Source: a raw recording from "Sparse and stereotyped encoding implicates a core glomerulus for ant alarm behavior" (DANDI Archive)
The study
The authors image odour-evoked calcium in the antennal lobe, the brain's first smell centre, of living clonal raider ants (Ooceraea biroi), giving alarm pheromones, general odorants or paraffin oil (negative control). They ask how alarm pheromones are represented across glomeruli and how alike this is between individuals.

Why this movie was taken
It is one trial of many, from the unilateral alarm pheromone set, and was not picked for what it shows. A worker 97-104 days into adulthood gets the alarm pheromone 4-methyl-3-hexanol (48%) from 2.3 to 7.3 s. Olfactory sensory neurons express GCaMP6s (ObirOrco-QF2, 15xQUAS-GCaMP6s); their axons in a glomerulus brighten as calcium rises. Right lobe; up is lateral, right is anterior, though the picture may be rotated or mirrored. Two-photon maximum projection of 8 of 33 planes (35-140 µm deep, 15 µm apart), so depth is lost. 40 volumes, about 1.2 s apart, 0-47.18 s; 0.385 µm per pixel. Left: fluorescence, dim planes brightened, fixed contrast. Right: largest dF/F among the planes against the first two volumes, black 0% or less to white +430%; falls are not shown. Sideways shifts were corrected per plane; depth drift or tissue movement can still cause speckle, patches or bright edges. Bleaching is not corrected.

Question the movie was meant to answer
Does fluorescence change in the antennal lobe around the odour pulse, and if so where, when and for how long?

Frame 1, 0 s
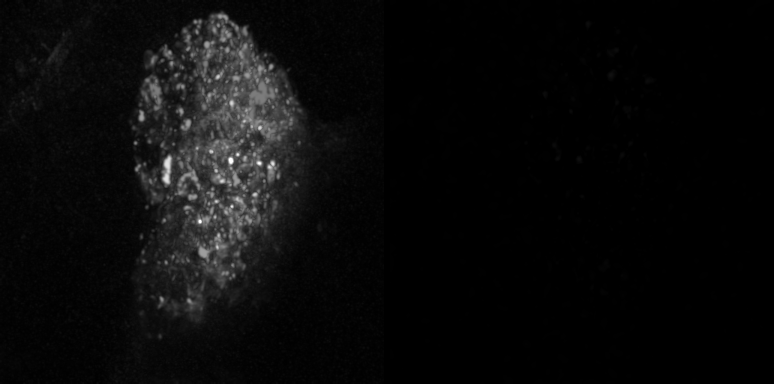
The antennal lobe is at rest here, before any odour has reached the antenna. It is built from glomeruli, knots of neuropil where olfactory sensory axons meet projection neurons and local interneurons. In insects generally, sensory neurons that share an odorant receptor converge on the same glomerulus, and clonal raider ants have roughly 500 of them, reflecting a greatly expanded receptor family. An odour opens receptor–Orco channels in the antenna, spikes travel down the axons, and calcium enters their terminals. Only Orco-positive sensory neurons carry GCaMP6s, so this movie reports the lobe's input, not its processed output.

The axons already outline an elongated lobe by their resting fluorescence, densely speckled with bright puncta and small patches. Those differences probably reflect how much GCaMP6s each terminal holds and how densely axons pack, as well as resting calcium, so a bright spot is not necessarily an active one. The dF/F map is almost black, with only faint specks, but this volume is part of its own baseline, so that cannot rule out steady spontaneous firing.

At 2.3 s, 4-methyl-3-hexanol will test whether an alarm signal recruits a few dedicated glomeruli or many, and how long their input lasts.

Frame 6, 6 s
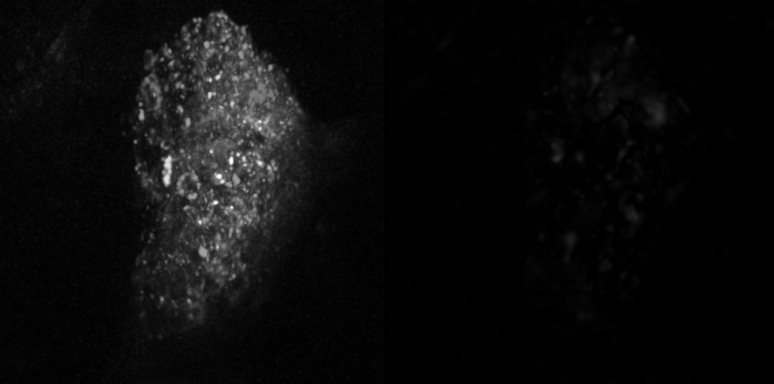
The sensory axons show no strong, clearly confined calcium rise during the first several seconds of alarm pheromone. A weak, scattered increase appears across the lobe in the first volume after odour onset and largely persists. An odour could do this by modestly exciting many receptor types, but the axons' structure argues that tissue movement contributes: one arch of axons becomes a more complete ring, nearby puncta appear or brighten, and others fade, all in one step. The brain probably shifted in depth, perhaps as the ant reacted to the stimulus, bringing other parts of the glomeruli into the sampled planes. In other Hymenoptera, sensory axons often occupy a glomerulus's outer rim, which would explain the ring.

By 6 s a broader patch near the lobe's anterior edge has strengthened from a faint earlier signal. This is the best candidate for odour-driven input, but an edge is also where movement misleads most. Whether it decays after 7.3 s will help separate the two.

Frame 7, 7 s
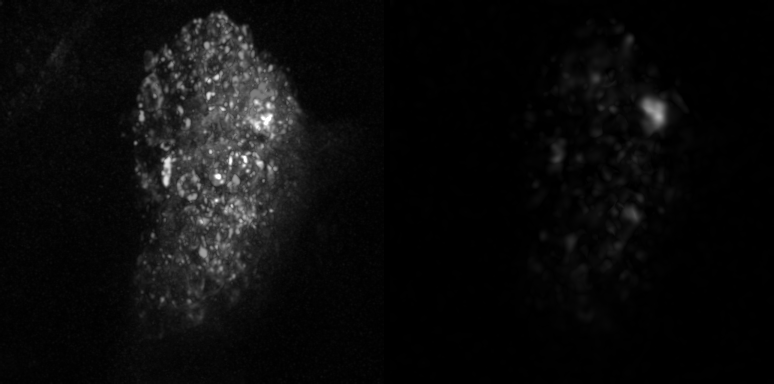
The sensory axons of one small region at the lobe's anterior edge now carry a strong calcium rise, which strengthens the case for this site as odour-driven input. Its dF/F climbs in one volume from a faint glow to nearly 300% at its hottest point, and the same terminals brighten by more than half in raw fluorescence. The ring of axons and the bright elongated cluster on the opposite side stay in place, so movement alone is an unlikely cause. The active area is about 10 µm across and slightly lobed, which would fit one glomerulus or a few neighbours overlapping in depth.

Probably neurons sharing one receptor type, or a few, are firing hard as the pulse ends. The steep rise comes 4–5 s after nominal onset. Much of that lag may be odour travelling from its vial: in other work with this kind of preparation and a vial olfactometer, calcium responses are typically not detected in the first five volumes [PMC11265976]. GCaMP6s kinetics add to it.

A second, weaker input starts in the same volume: a compact medial patch more than doubles its dF/F to about 50%, and its terminals brighten by roughly a fifth in raw fluorescence. Posterior and lateral speckle also grows, and there small movements remain likely.

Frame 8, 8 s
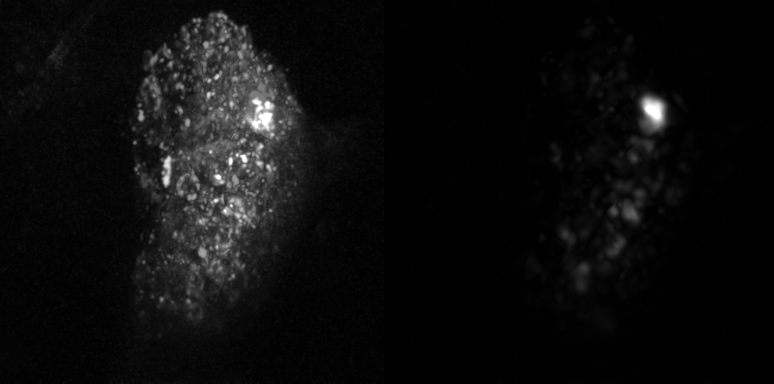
The sensory axons at the anterior edge are driven harder still, although the pulse has nominally just ended. The core of this site now reaches the top of the dF/F scale, at least +430%, and its cluster of terminals brightens in raw fluorescence without spreading much. Calcium stays confined, as expected if one receptor type, or very few, dominates the response. A dimmer lobe on its medial side may be a weaker neighbouring glomerulus or part of the same one at another depth. The continued rise probably reflects odour still reaching or clearing from the antenna plus slow GCaMP6s kinetics.

The weaker tier of input is broadening medially. The compact patch there keeps strengthening in place, and another patch near the lobe's medial end joins it; the terminals of both are now roughly 40–55% brighter than at rest in raw fluorescence. Meanwhile the posterior patch and much of the lateral speckle fade, so the lobe is not brightening uniformly. A shift in depth could still add to the faintest patches, but it is a poor explanation for these two.

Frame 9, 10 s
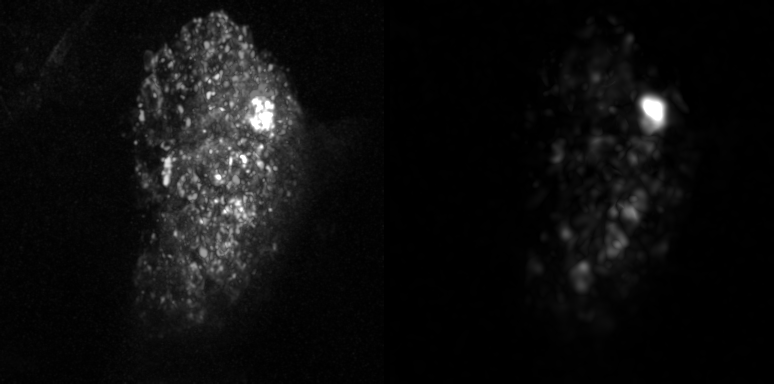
The sensory axons at the anterior edge are still loaded with calcium more than 2 s after the nominal pulse end. The region at or above +430% widens within nearly the same outline, and in raw fluorescence the terminals fill in as a rounded, granular cluster, as if more of one glomerulus's terminals were bright. Saturation hides whether its core is still climbing. Lingering odour, continued firing and slow GCaMP6s decay could each sustain it.

The weaker medial tier also strengthens in place. Several compact patches persist from the last volume, and one now has a partly ring-like outline about the size of a small glomerulus, which favours modest input to several glomeruli over random speckle.

Caution is still needed: the posterior patch that had faded returns, faint signal spreads laterally, and in raw fluorescence the bright elongated posterior cluster breaks up while the nearby ring becomes less distinct. The tissue has probably shifted in depth again, so some weak gains are likely movement.

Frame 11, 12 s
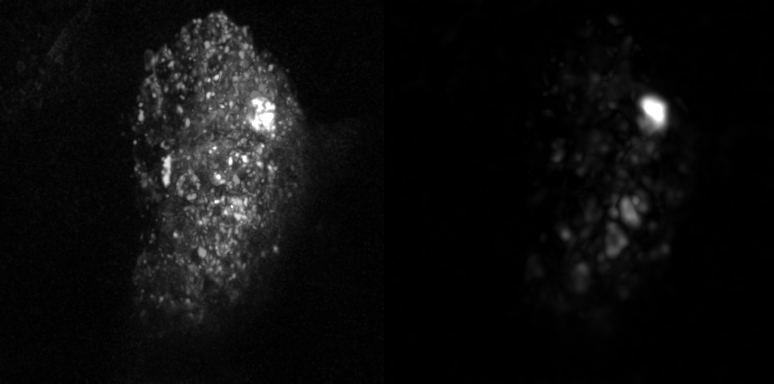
The weaker medial input is now separating into what look like distinct glomeruli, while the sensory axons at the anterior edge stay loaded with calcium almost 5 s after the nominal pulse end. Two neighbouring medial patches hold their positions and become better defined: one fills in as a compact oval, its terminals about 70% brighter than at rest in raw fluorescence, the other forms a roughly triangular rim around a dimmer centre, each close to the main site in size. In raw fluorescence, the posterior elongated cluster and the nearby ring regain their earlier form, suggesting the tissue has moved back in depth. Because the two patches survive that reversal, modest odour-driven input is now more likely than movement.

The most medial patch behaves differently. Its terminals had doubled in raw fluorescence at 10 s and now drop back by roughly a fifth, so it probably received a real but briefer input. Much of the faint lateral and central signal also recedes, and that was probably largely movement.

The main site has stopped climbing. Its saturated area shrinks by about a fifth from 10 s and the mean signal slips by about 5%, the first hint that calcium clearance has caught up with entry. Lingering odour or sustained firing probably keeps the fall this slow, beyond GCaMP6s decay alone.

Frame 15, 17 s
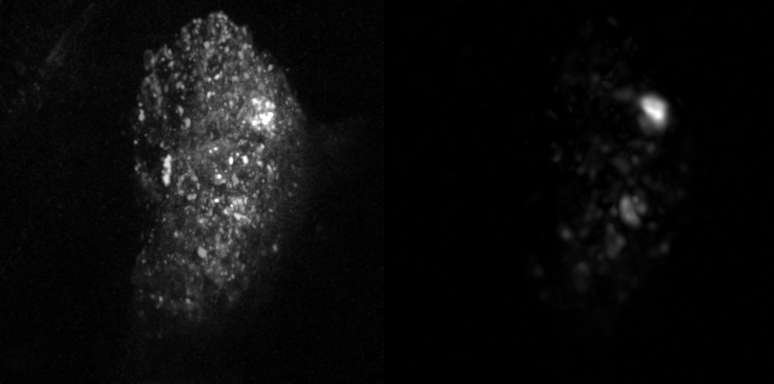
The strongest sensory input is now clearly waning, so calcium in its axon terminals is being cleared faster than it enters. At the anterior-edge site the mean signal falls by about a fifth from 12 s, the region at or above +430% shrinks over successive volumes to a narrow core, and the same terminals dim in raw fluorescence. The bright elongated cluster stays in place with little loss, which argues against bleaching or a general shift as the main cause. Still, dF/F remains very high almost 10 s after the nominal pulse end. GCaMP6s decay alone would probably have removed more by now, so lingering odour or continued firing likely contributes.

The weaker medial glomeruli part ways: the oval one largely holds, while the triangular one changes little until 16 s and then dims within one volume. Its input may be ending sooner, but the nearby ring also looks less distinct, so a small depth shift could contribute. A faint patch posterior to the main site is too weak and new to call a response.

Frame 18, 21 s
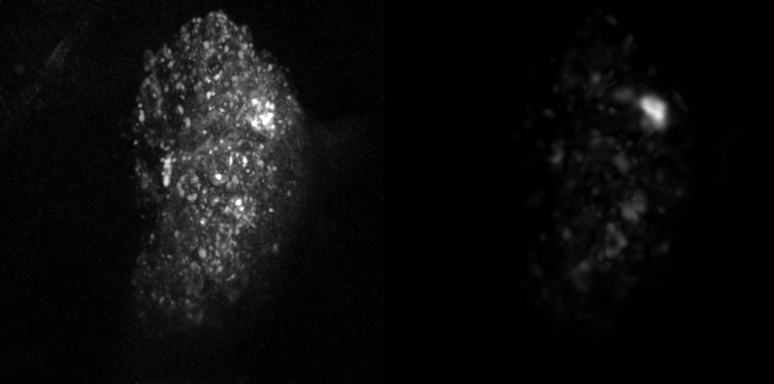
The strongly driven sensory axons still hold a large calcium load, with dF/F very high more than 13 s after the nominal pulse end. The brain, however, has moved to a new depth at 18 s, so the rate of unloading is hard to read here. The anterior-edge site ticks up slightly in that volume, then slips by about a tenth while its brightest core thins. The high level still fits lingering odour or continued firing, beyond GCaMP6s decay alone, but the slope should not be taken at face value.

The weaker medial glomeruli change in a way that looks less like input switching. The oval one breaks into a dimmer, lobed patch in the same volume as the shift, then dims only slowly; the triangular one regains its rim around a darker centre. In raw fluorescence, different puncta become prominent near the oval site, then the posterior elongated cluster thins and the medial lobe changes texture. The depth shift probably explains these changes, along with the wider faint speckle and the thin streak at the anterior margin. The triangular rim's return weakens my earlier suggestion that its input was ending sooner, and the oval's break-up cannot be read as a clean end to its input.

The faint patch just posterior to the main site grows and its terminals brighten a little, but it does so mostly within this shifted position, so a late, weak response remains uncertain.

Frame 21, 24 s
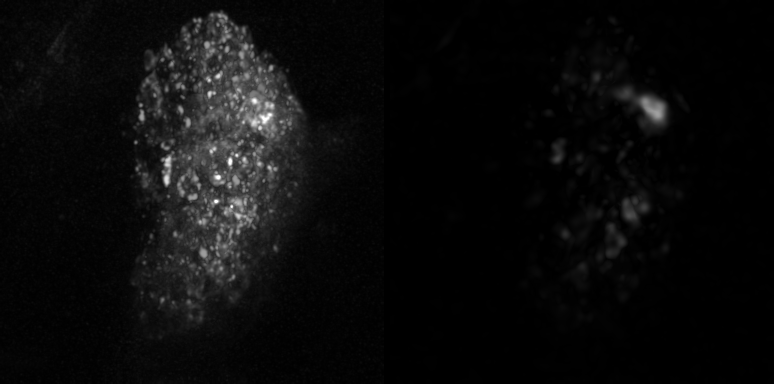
The strongly driven sensory axons are now losing calcium more plainly, with entry no longer keeping pace with clearance about 17 s after the nominal pulse end. At the anterior-edge site, dF/F falls with each volume until its hottest point is near 270%, and the same terminals dim in raw fluorescence. Bound odour leaving slowly or residual firing could explain this long tail.

The last drop, more than a quarter of the signal in one volume, is exaggerated by movement: at 24 s the ring of axons and posterior elongated cluster become clearer and the central patch and diffuse speckle recede, as the tissue slips back close to its position before 18 s. Yet compared with 17 s, when the tissue lay in a similar position, the site has lost about 40% of its signal, so most of the longer decline is real. Its medial lobe drops further than the core, so the two may be separate sets of terminals, or the same ones cut at a different depth.

The oval medial glomerulus tightens into a compact body beside a smaller lobe, while the triangular one fades but keeps its rim. Both outlasting the shift supports prolonged weak input. The faint patch posterior to the main site reaches about 80% at 23 s and slips at 24 s without vanishing, which makes it a candidate for a late, weakly driven neighbour, though the shift may have inflated it.

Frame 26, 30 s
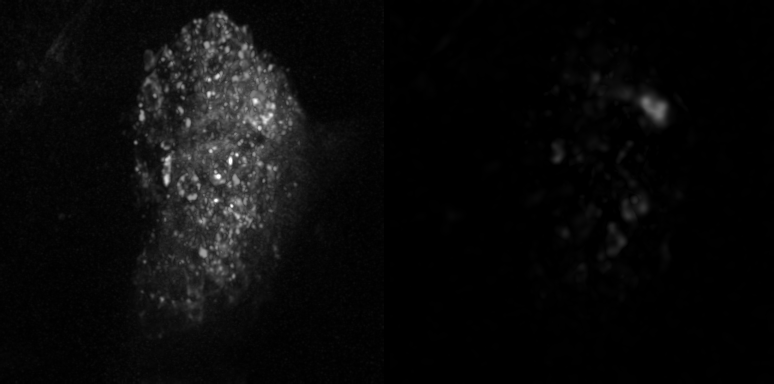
The sensory axons keep losing calcium steadily, with the strongest input fading over tens of seconds rather than switching off. At the anterior-edge site the mean signal falls by more than a quarter between 24 and 30 s, and even its hottest point is now just under 200%, nearly 23 s after the nominal pulse end. The ring of axons and posterior elongated cluster stay in place, so this is a cleaner view of decay than the last interval. The site also contracts: its medial lobe has nearly gone while the core remains, as if two sets of terminals were unloading at different rates.

GCaMP6s usually decays within a few seconds, so the axons are probably still firing, perhaps because odour lingers around the receptors. In flies, intense odour also keeps sensory neurons firing after the pulse, on a scale of seconds, and there too lingering odour and slow receptor signalling were not separated [PMC4994068].

The weaker medial input is ending alongside it. The oval glomerulus loses about 40% of its dF/F and becomes more rim-like, its terminals less than a tenth above their resting raw fluorescence; the triangular one dims by about a third and is back at its resting level. What remains there could be weak firing or a small offset from the baseline depth. The faint patch posterior to the main site fades to about half, so it remains only a tentative responder.

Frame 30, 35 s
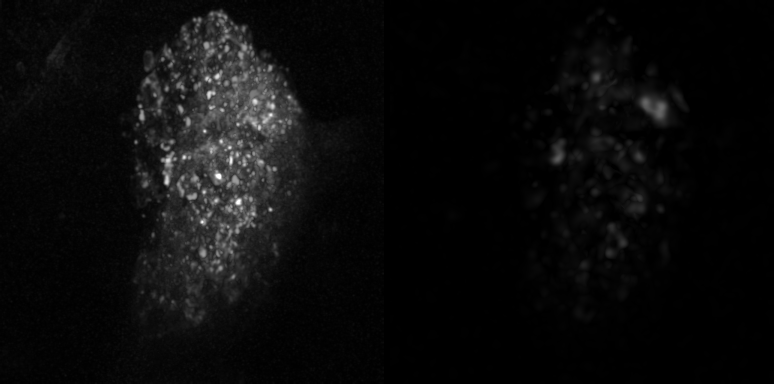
The lobe shows no convincing new odour input here. The strongly driven axons lose a little more calcium up to 33 s, and then the brain probably shifts in depth again. Before the shift the anterior-edge site has dropped to a mean just under 100%, with its hottest point around 160%; as the tissue moves it rises by about a tenth, a change of position rather than renewed firing. The site keeps its lobed outline, so prolonged firing there remains the best explanation almost 28 s after the nominal pulse end.

At 34 s, weak signal appears across the whole lobe within two volumes, the posterior patch strengthens and a thin streak returns along the anterior margin. Broad late excitation could do this, but in raw fluorescence the posterior elongated cluster thins, the ring loses definition and different puncta become prominent. The same combination appeared around 21 s, suggesting the brain moves back and forth between similar positions, perhaps as the ant moves or its muscles contract.

The oval medial glomerulus breaks up and the triangular rim fragments with the shift. The terminals of both were already close to their resting raw fluorescence before it, so their weak input had probably nearly ended and the break-up itself is movement.

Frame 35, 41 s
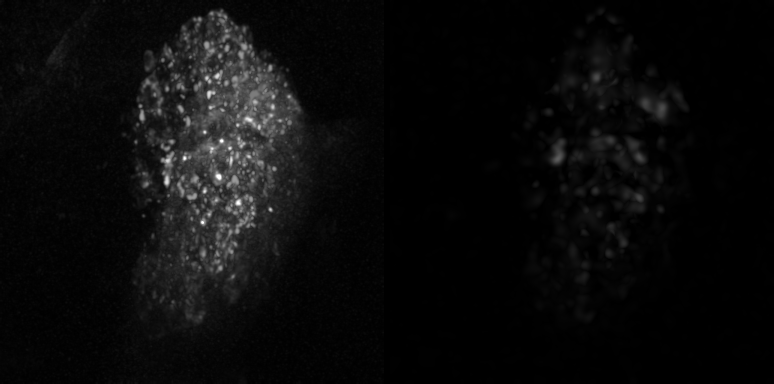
The strongly driven sensory axons keep losing their calcium signal. At the anterior-edge site the mean dF/F drops by more than 40% from 35 to 41 s, to a hottest point near 125%, and its core fades into two dim lobes of similar strength, now slightly dimmer than the posterior patch. Its terminals also lose contrast in raw fluorescence. After about 36 s the rest of the lobe changes little from volume to volume, as if the brain had largely settled at its shifted depth. The absolute level therefore carries an offset, but the continuing fall is probably mostly quieting axons.

From 38 s a curved band just medial to this site strengthens and then slowly weakens again. Delayed input more than 30 s after the pulse is possible, but its terminals barely exceed their resting raw fluorescence, and new puncta and a short bright streak appear near it, so a local movement explains it better. The oval medial glomerulus becomes streaky and the triangular one stays faint, both at or near resting brightness, so neither shows clear input any more.

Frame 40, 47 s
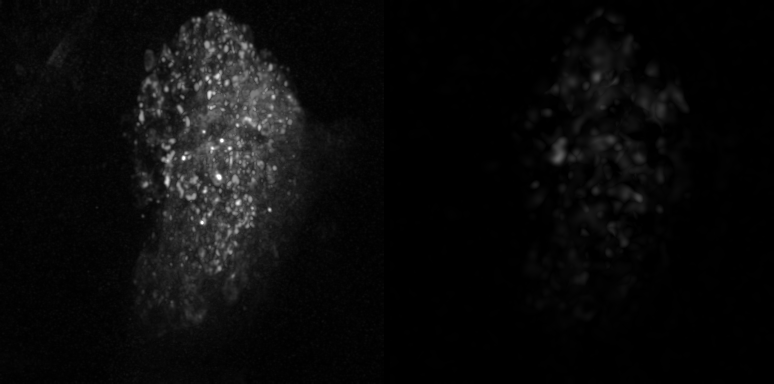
The strongly driven sensory axons have lost nearly all of their calcium signal by the movie's end, 40 s after the pulse. At the anterior-edge site the mean dF/F is down to about 40%, roughly an eighth of its peak, with its hottest point under 100%, and its terminals are within about 5% of their resting raw fluorescence. The posterior patch holds and is now the brightest. Most puncta also hold their positions in raw fluorescence, so the brain has largely settled at its shifted depth, and a fall confined mainly to this site points to quieting axons, although the nearby curved band dims too. The residue could be a little lingering input or the depth offset.

Overall, one glomerulus or a small cluster dominates, rising from about 6 s, peaking near 10 s, halving by about 24 s and fading almost completely by 47 s. A few medial glomeruli receive weaker input that starts at 7–8 s, is strongest at 10–12 s and is nearly over by about 30 s. That suggests sparse strong input, but attributing it to the pheromone requires repeat trials and the paraffin-oil control.

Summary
Odour-driven sensory axons carry spikes from the antenna into antennal lobe glomeruli, where calcium enters their terminals and GCaMP6s reports it. In insects generally, axons sharing a receptor converge on one glomerulus, so the pattern of active glomeruli reflects which receptors an odour engages.

At rest (0 s) the axons outlined the lobe with little dF/F. Weak, scattered gains came in the first volume after the valve opened (pulse 2.3–7.3 s), too early and too patchy to separate from tissue movement. From about 6 s one anterior-edge site about 10 µm across strengthened; it rose steeply at 7 s, reached at least +430% by 8 s and peaked at about 10 s. It then declined, halving by about 24 s, with its hottest point just under 200% at 30 s and under 100% at 47 s. A few medial glomeruli received weaker input, starting at 7–8 s, strongest at 10–12 s and nearly over by about 30 s. Depth shifts, clearest from 18 to 23 s and after 34 s, distorted weak signals.

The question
Yes, most clearly at one place. Sensory axons in one glomerulus, or a small cluster, at the anterior edge brighten from about 6 s, peak near 10 s and fade over tens of seconds to near their resting brightness. The 8 s and 17 s frames show this best, because the same terminals change in raw fluorescence while neighbouring landmarks largely hold still. Saturation hides the exact peak. Weaker medial responses are real in at least an oval glomerulus (12 s), whose terminals became about 70% brighter, and probably in two or three others. The scattered signal at 47 s is mostly movement.

Other trials support this. A repeat of the same odour in the same ant drove the same anterior site and medial patches on the same schedule. A different alarm compound, 6-methyl-5-hepten-2-one, left the anterior site silent during and just after its pulse. Two other ants given this odour also showed a few small, strong sites rising at 6–8 s and fading over tens of seconds, though not all in matching places. No paraffin-oil trial was examined, so a response to air or solvent is unlikely but not excluded.

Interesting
1. The dominant input outlasts the nominal pulse by tens of seconds, longer than GCaMP6s decay alone should. Lingering odour or persistent receptor firing could prolong an alarm signal. I am confident of the slow decay, which recurs in the repeat trial and in other ants, but not of its cause. In flies, intense odour prolongs sensory firing after the pulse, though over seconds, and the cause was also left open [PMC4994068]. Measuring odour at the antenna with a photoionisation detector while recording sensory neuron spikes would separate them.

2. Some weak medial patches become rim-like (triangular by 12 s, oval by 30 s). Sensory terminals may concentrate in a glomerulus's outer shell, leaving the core to other neurites. Confidence is moderate to low, since depth shifts alter these shapes. Finer z-sampling plus synaptic and projection-neuron labelling would test it.

3. The tissue probably shifted within about a second of the valve opening, before the clear odour response. A similar early step appears in the repeat trial and in one of the two other ants, so it may be locked to the valve, through a change in airflow or the ant's reaction to it, rather than to the alarm signal. Confidence is low to moderate. Filming the antennae and body during imaging, with paraffin-oil trials, would show whether movement follows the valve or the odour.

